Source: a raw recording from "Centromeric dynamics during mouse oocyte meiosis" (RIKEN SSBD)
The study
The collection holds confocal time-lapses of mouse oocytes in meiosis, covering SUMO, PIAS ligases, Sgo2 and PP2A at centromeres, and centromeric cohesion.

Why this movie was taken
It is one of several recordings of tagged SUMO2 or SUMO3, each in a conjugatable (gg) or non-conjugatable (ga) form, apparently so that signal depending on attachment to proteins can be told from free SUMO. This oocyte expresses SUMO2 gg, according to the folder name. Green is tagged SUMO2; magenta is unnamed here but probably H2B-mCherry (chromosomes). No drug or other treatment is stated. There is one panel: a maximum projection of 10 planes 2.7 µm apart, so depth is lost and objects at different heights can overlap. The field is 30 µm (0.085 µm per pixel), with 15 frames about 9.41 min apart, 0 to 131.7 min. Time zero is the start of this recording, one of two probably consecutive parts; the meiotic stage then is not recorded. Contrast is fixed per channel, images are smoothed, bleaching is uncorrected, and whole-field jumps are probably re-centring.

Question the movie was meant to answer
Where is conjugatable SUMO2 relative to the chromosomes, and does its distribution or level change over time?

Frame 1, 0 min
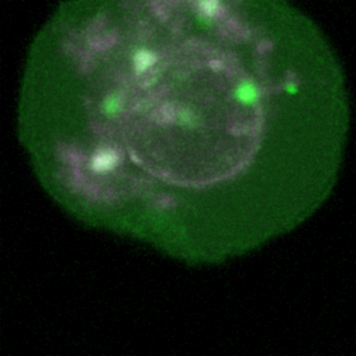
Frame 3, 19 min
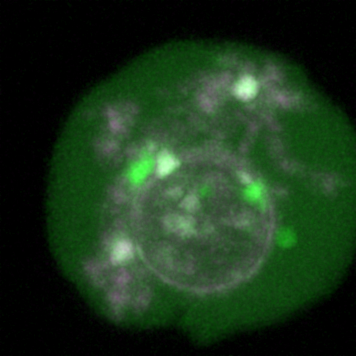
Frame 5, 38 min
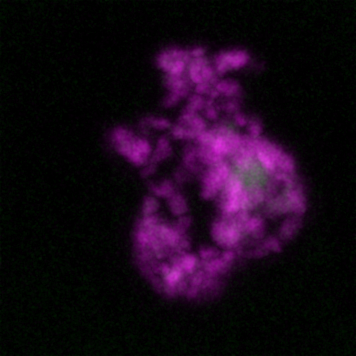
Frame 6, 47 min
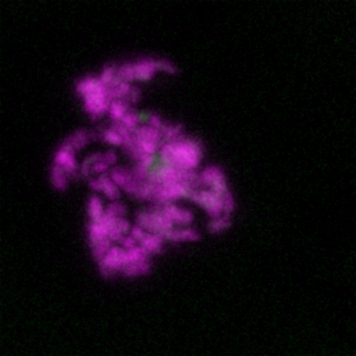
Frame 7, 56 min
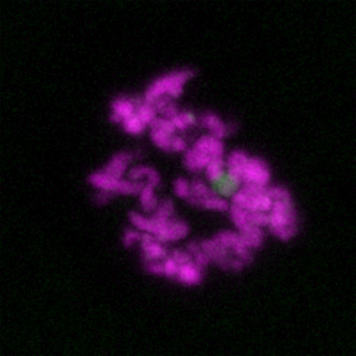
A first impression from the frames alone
SUMO2 bodies dissolve and the nuclear pool drops while the boundary, nucleolar rim and loose chromatin are still in place. Frames: at 19 min SUMO2 fills the nucleus and its foci are bright. At 28 min the nucleoplasmic signal has about halved and nearly all foci are gone. The nuclear outline, the H2B-marked nucleolar rim and uncondensed chromatin remain until that frame, and thick condensed chromatin appears only at 38 min. Leakage through loosening pores would explain the diffuse loss and the cytoplasmic rise. It does not by itself explain why concentrated bodies dissolve at the same time, unless they exchange quickly with the diffuse pool or are actively deconjugated. Inference: a sharp SUMO switch, by SENP activity or Cdk1-dependent dissolution of condensates, may be one of the earliest nuclear events of resumption. It was caught in one frame only.

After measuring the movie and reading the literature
SUMO bodies vanish as the egg nucleus opens
In three of three mouse egg cells, compact bodies rich in the small protein tag SUMO2 disappeared around the time the nucleus opened; in only one of the three had they clearly faded one 9-minute frame before any leak could be seen, so the order is a lead rather than a result.

The tests that would settle the order and cause could not be run: no inert reporter, no envelope marker, no unprojected stack, and no non-conjugatable SUMO2 before GV breakdown in the movies opened.

The first reader saw SUMO2 bodies and half of the nuclear SUMO2 disappear between two frames while the nucleus still looked whole. The pixels agree. From 19 to 28 min the nucleoplasm falls to 48% and bodies lacking dense chromatin go from four to none. Nuclear disc, nucleolar rim and loose chromatin remain. Dimming the earlier frame equally leaves bodies detectable, so they are lost beyond uniform dilution; SUMO2 on dense chromatin is too. Such body loss around GV breakdown occurs in three of three oocytes.

The diffuse loss is ordinary. At 28 min the cytoplasm has already risen about half of the way to its later level, so the envelope leaks while its outline is still visible, as in mitotic cells. The main movie therefore gives no order, and one frame earlier its bodies were not reduced.

One of three oocytes gives an order. In L19, frames 4 to 5, chromatin-free bodies lose 83% of their excess after four stable frames. Meanwhile the nucleoplasm gains 49%, the outline is smooth, and no cytoplasmic rise is detected. The nucleus has emptied one frame later. Adding that rise to frame 4, or raising its gain, leaves the bodies in place. L21 agrees at some cut-offs only.

Several measurements weaken this. L19 has two detected bodies, and one is still bright. SUMO2 also fell on dense chromatin by 23% and on loose chromatin by 38% in that frame. Red nucleoplasm rose as much as green, so bleed, optics or volume may contribute. The cytoplasm is almost wholly clipped at black, which could hide slight leakage.

Could the projection have produced it? A maximum projection cannot dim a body by overlap, but bodies about 2-2.5 um wide can fall between planes 2.7 um apart or leave the stack at re-centring. That is unlikely for a loss in three of three oocytes, but possible for the timing in L19.

So body loss is seen; its lead over leakage is a one-oocyte lead; the proposed SENP or Cdk1 switch is untested. The nearest paper opened links SENP3 to GVBD without timing bodies against leakage. The source paper was not found. Next: 30-second, full-depth imaging with an inert reporter, gg against ga.

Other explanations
1. Simple leakage, with bodies in fast exchange with the soluble pool. For: in the main movie both fall in one interval while cytoplasm rises, and bodies were not reduced the frame before. Against: L19 loses its bodies while the soluble pool rises. About 25% as sole cause of body loss; very likely for the diffuse pool.
2. Imaging depth: bodies move out of the 27 um stack or between planes. For: 2.7 um spacing against bodies about 2-2.5 um wide, re-centring, only two bodies in L19. Against: nucleolus, chromocentres and outline persist in the same frames, and the bodies do not return in 3 of 3 oocytes. About 20% for the L19 timing; less for the loss itself.
The next three concern cause or identity, are not exclusive, and none was tested:
3. DeSUMOylation by SENPs. SENP3 lies outside the nucleolus in GV oocytes and its knockdown impairs GVBD, but nothing here separates conjugated from free SUMO2. About 30%.
4. General Cdk1-driven disassembly of nuclear condensates with SUMO2 as passenger (established M-phase behaviour). About 50%.
5. Bodies are aggregates of overexpressed tagged SUMO2. About 20%; endogenous staining would decide.

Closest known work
Nearest: PMC4616058 (opened), SENP3 in mouse oocytes; knockdown impairs GVBD and lowers SUMO-2/3 conjugates. Same: SUMO-2/3, mouse oocyte, resumption. Differs: fixed cells and blots; the passages read report no body loss and no timing against leakage. Left as possibly new: live loss of SUMO2 bodies in 3 of 3 oocytes, and its lead over visible leakage in 1 of 3.
PMC8823707 (opened): in chicken DT40 cells the nuclear barrier leaks before visible lamin disassembly. Same: leakage with a boundary still visible, as in the main movie. Differs: mitosis; no SUMO passage returned.
PMC11503394 (opened): review of the mouse oocyte karyosphere; permeability changes before visible breakdown, and the karyosphere persists for a while after GVBD. Same: persistence of the nucleolar rim. Differs: no SUMO passage returned.
PMC9530788, PMC11496499, PMC5222697 (not opened; titles and openings only): nuclear condensates; Aurora-B SUMOylation in oocytes; SUMO network in worm oocytes.

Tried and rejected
- Focus threshold at twice the nucleoplasm: confounded by changing background, replaced by a fixed-excess, chromatin-independent mask.
- Nuclear-edge width as a leakage marker: 1.4-2.6 um with no trend, not informative.
- Red nucleoplasm as an inert reporter: rejected; it keeps a near-constant ratio to green (0.15-0.19), so it may be green bleed. The alternative, a real or optical rise, is kept as a caveat.
- gg/ga comparison: the ga movie opened starts after GV breakdown. For L19, the last frame of part 2 resembles the first frame of part 1, so part 2 probably comes first.
- Claim in my first draft that bodies go before SUMO2 leaves dense chromatin: withdrawn, because both fell in the same L19 frame.
- Side finding, not pursued: some SUMO2 stays in the nucleolar body after the nucleoplasm has emptied, then shrinks to a small green dot.

